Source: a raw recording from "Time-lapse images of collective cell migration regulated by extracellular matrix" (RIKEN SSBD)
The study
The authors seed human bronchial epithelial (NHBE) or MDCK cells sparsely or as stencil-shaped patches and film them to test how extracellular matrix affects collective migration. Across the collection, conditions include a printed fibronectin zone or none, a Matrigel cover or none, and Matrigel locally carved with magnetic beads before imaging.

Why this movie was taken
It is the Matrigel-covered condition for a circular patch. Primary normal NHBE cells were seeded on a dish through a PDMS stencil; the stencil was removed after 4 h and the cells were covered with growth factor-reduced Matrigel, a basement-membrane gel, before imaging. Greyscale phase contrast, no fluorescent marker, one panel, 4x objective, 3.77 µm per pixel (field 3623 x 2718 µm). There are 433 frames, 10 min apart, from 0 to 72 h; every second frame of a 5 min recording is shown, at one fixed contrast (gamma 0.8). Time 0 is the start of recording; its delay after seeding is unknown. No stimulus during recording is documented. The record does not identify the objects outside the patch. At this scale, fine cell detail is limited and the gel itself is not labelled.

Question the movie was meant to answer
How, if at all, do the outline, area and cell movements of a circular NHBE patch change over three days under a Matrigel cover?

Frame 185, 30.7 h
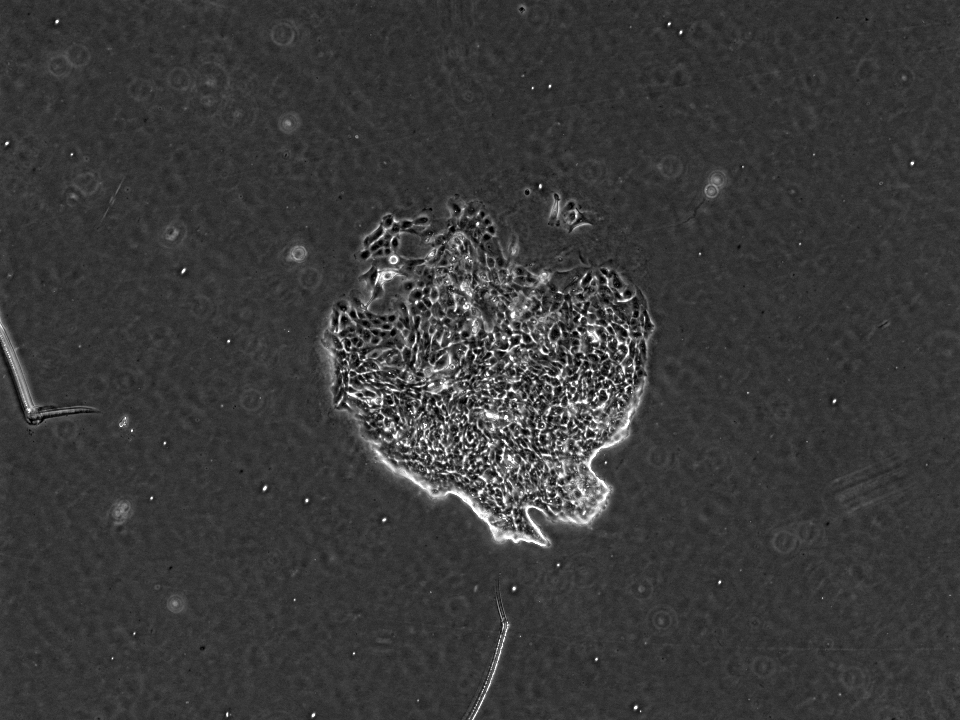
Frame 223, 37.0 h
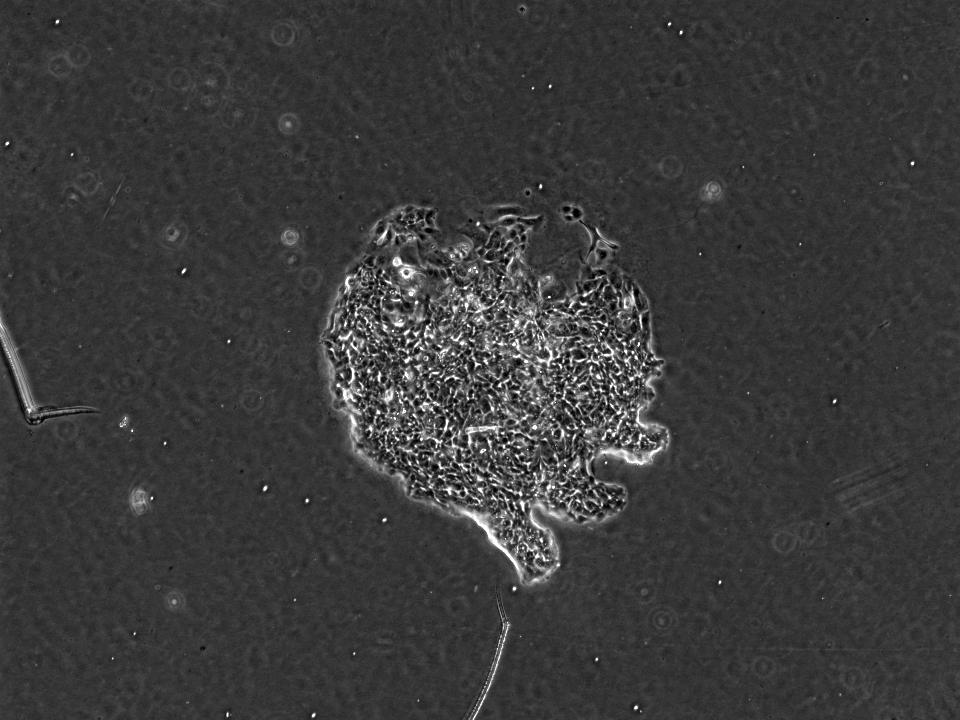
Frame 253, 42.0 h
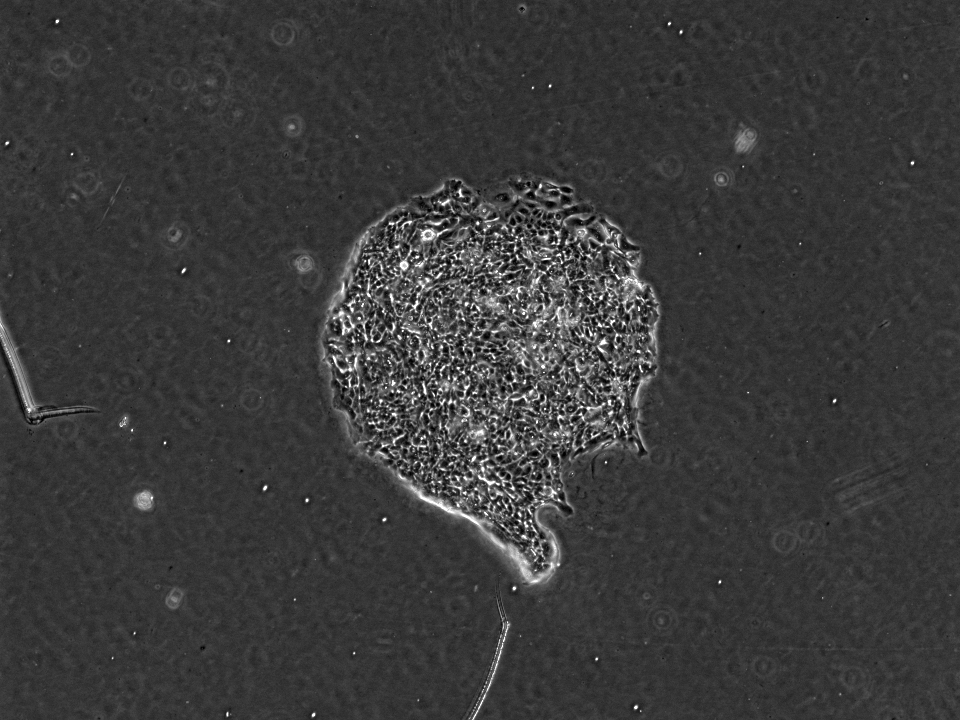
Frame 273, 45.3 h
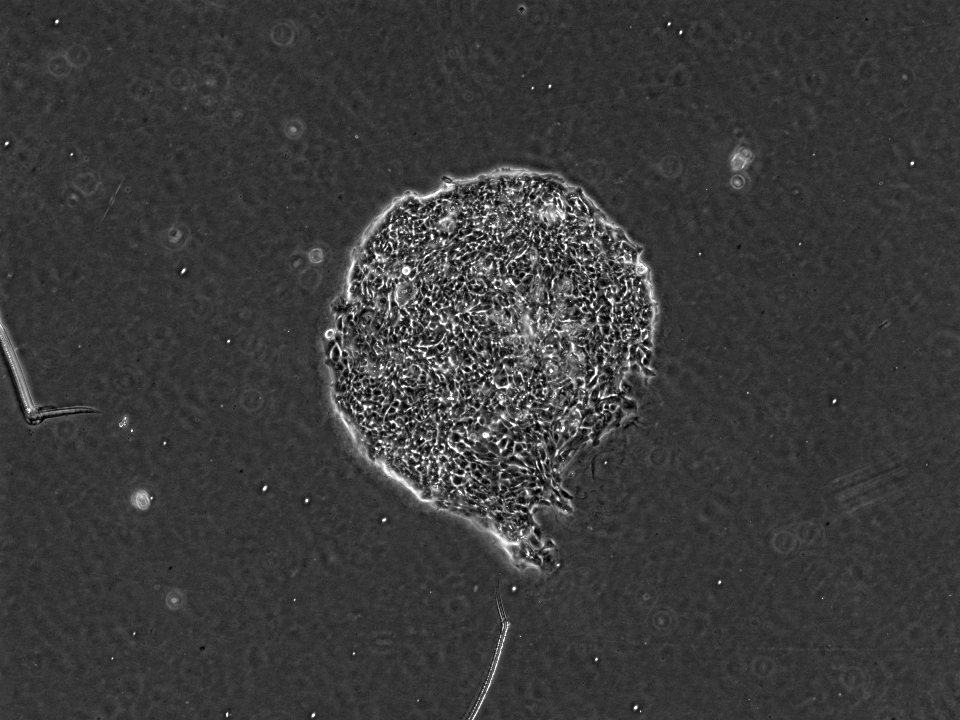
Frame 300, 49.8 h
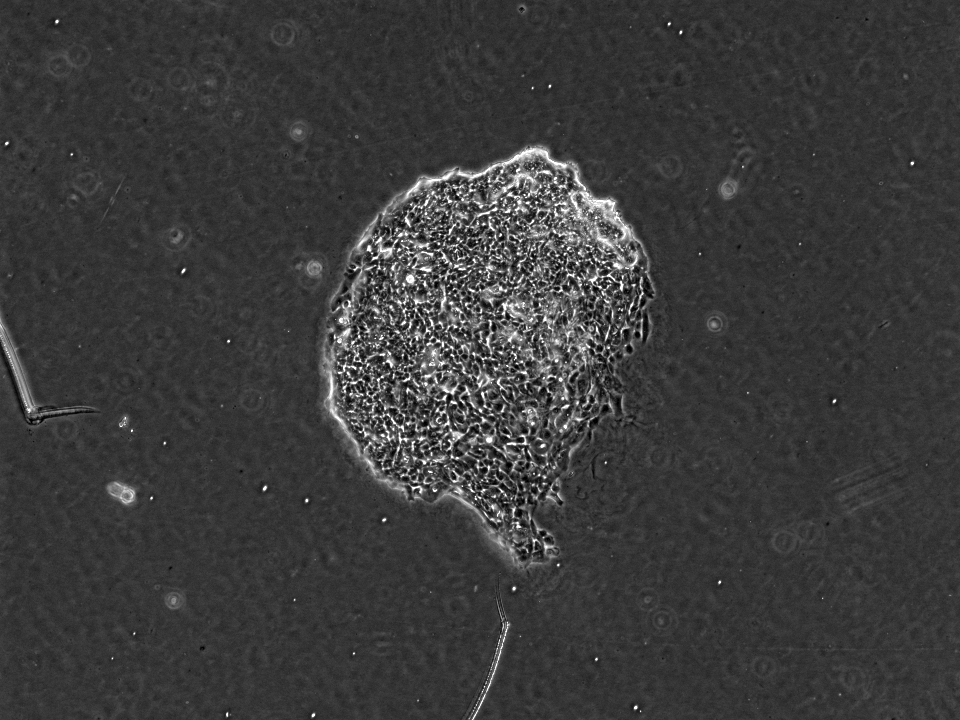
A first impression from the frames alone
New lower-right spikes appear where withdrawn lobes stood about a day earlier, with clefts in the same places. Seen: the two lobes withdraw between about 38 and 44 h. When the clockwise stream reaches this flank at about 63 h, new spikes grow out. By eye on the close-ups, their tips at about 70 h lie within roughly 100 µm of the former lobe tips. The deep cleft between them falls within about 50 µm of the old cleft, and a second cleft nearer the tail also seems to recur. The sheet has meanwhile reversed and begun rotating, so different cells probably form the new spikes. A tiny fixed speck lies in the main cleft both times and appears never to be covered. Inference: the place remembers the edge pattern, through channels or matrix left by the old lobes, or through a local obstacle. The notes describe the spikes as new protrusions and do not make this link.

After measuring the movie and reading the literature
Returning cell sheet refills ground it left
In one patch of human airway cells under a gel, an edge that had withdrawn grew back about a day later almost only into ground it had held before, and one notch in the edge reappeared to within about 20 micrometres.

What cannot be tested comes first: one patch was filmed, no other movie was available, the gel and matrix are unlabelled, and cells were not tracked. The cause is therefore inferred; the pattern is seen.

Between about 25 and 37 h the airway sheet pushed out two lobes and a tail at its lower right. The lobes withdrew by about 43 h while the tail stayed; from about 62 h spikes grew back. Background shifts are below one pixel, and the events are plain in raw frames, so drift, averaging or excerpting did not make them. Halo does blur fine outline detail.

The return is confined. At five of five times, 95-99.5% of newly taken ground had been held before, against 74-89% for an even advance and 66-77% for ground at matched distance; excluding the tail gives the same answer, though early on one rotation null reaches 99%. Over the same hours the upper and upper-right margins, already at their old limit, entered new gel. Two of two earlier refills also kept to old ground, 96% and 88% against 30% and 35% for an even advance, matching the paper's return to the seeded shape.

Detail recurs only partly. Both lobe tips end within about 20 um of their former positions. One cleft of three recurs independently; one borders the tail and one is new. Profile significance is modest (p 0.013-0.07).

Vacated ground keeps a trace: at four of four matched distances from the cells its fine texture rose, while unvisited ground barely changed. A crease stood where the main cleft's edge had been and would return, to about 15 um. This supports a place-bound trace, but not whether it is a channel, matrix or both.

The strongest rival is fixed obstacles. The speck in the main cleft predates the lobes and was not covered, and four of four specks listed on this flank lie at its earlier outline, closer than random points, though they were picked afterwards. Elsewhere seven of twelve reached specks were overrun. Obstacles do not explain the trace, but may well help set the cleft. Flow of 28-42 um/h along the flank makes return of the same cells unlikely.

The source paper already argues that these cells carve Matrigel, leave fibronectin and reuse tracks; footprint-guided migration without a gel cover is also known (PMC8257581). New here, in the parts read, is the refilling of self-made multicellular lobes with one recurring cleft. I judge it a real single-patch case of a known kind. Labelling gel and fibronectin, removing the speck as a cause, and tracking cells would decide it.

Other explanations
1. Pre-existing obstacles or stiff gel spots. FOR: the main speck and a faint streak predate the lobes and the speck was not covered. All 4 fixed specks I listed on this flank lay 8-14 um from its outline at frames 215 and 223 (random points about 70 um; p = 0.001-0.0025), and 11-47 um at 424 and 433 (p = 0.02-0.04). The four were chosen after seeing the outline, so p is too favourable. AGAINST: 7 of 12 specks reached by the sheet went 37-163 um inside it; of the 5 that stayed shallow (14-21 um), 4 are on this flank. The main cleft's edge bends about 45 um short of its speck (inference). Specks do not explain the texture trace. About 20% as main cause of the refill, about 40% for the main cleft.

2. Retained tail as anchor: explains the second cleft; the other lobes left entirely, and the result holds without the tail.

3. Chance or ordinary spacing of edge fingers: above all nulls, but only two lobes and one independent cleft, p 0.013-0.07. About 7%.

4. Same cells returning. Flow was retreat at up to 30 um/h, then 28-42 um/h down-left (clockwise) at about 60-70 h; replacement is likely but untracked. About 3%.

5. Drift, splice or outline artefact: drift and repeated frames excluded; halo affects outline detail but lobes, withdrawal and main cleft are plain in raw frames.

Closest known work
Nearest: PMC8239002 (opened, read in large part), same cells, gel and apparently same movie. Same: carved and fibronectin-marked tracks are reused, and the collective returns to its seeded shape. Left as new: self-made lobes beyond the seeded disc are refilled after withdrawal, measured against nulls, and one cleft recurs beside a visible crease.

PMC8257581 (opened, passages read): cells on 1D and 2D micropatterns leave long-lived footprints that favour previously visited ground. Same principle; differs in having no gel cover, no multicellular lobes and no cleft recurrence in the passages read.

PMC10431708 (abstract only): fibroblast tracks on the substrate guide cancer cells as a spatial memory; different cells and material.

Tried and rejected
The first, smoothed segmentation bridged the clefts and was replaced. The first flank correlation was contaminated by positions with no background and was redone on the valid stretch. The unmatched texture test could have reflected distance from the cells and was repeated distance-matched, with the same outcome. The crease enters the mask in some withdrawn frames, so cleft edges were read from raw intensity. My first reading that the extra cleft fills by the end was an outline effect. My first reading that specks argue against an obstacle was too strong. Cell replacement was inferred from flow. Further searches found nothing closer.

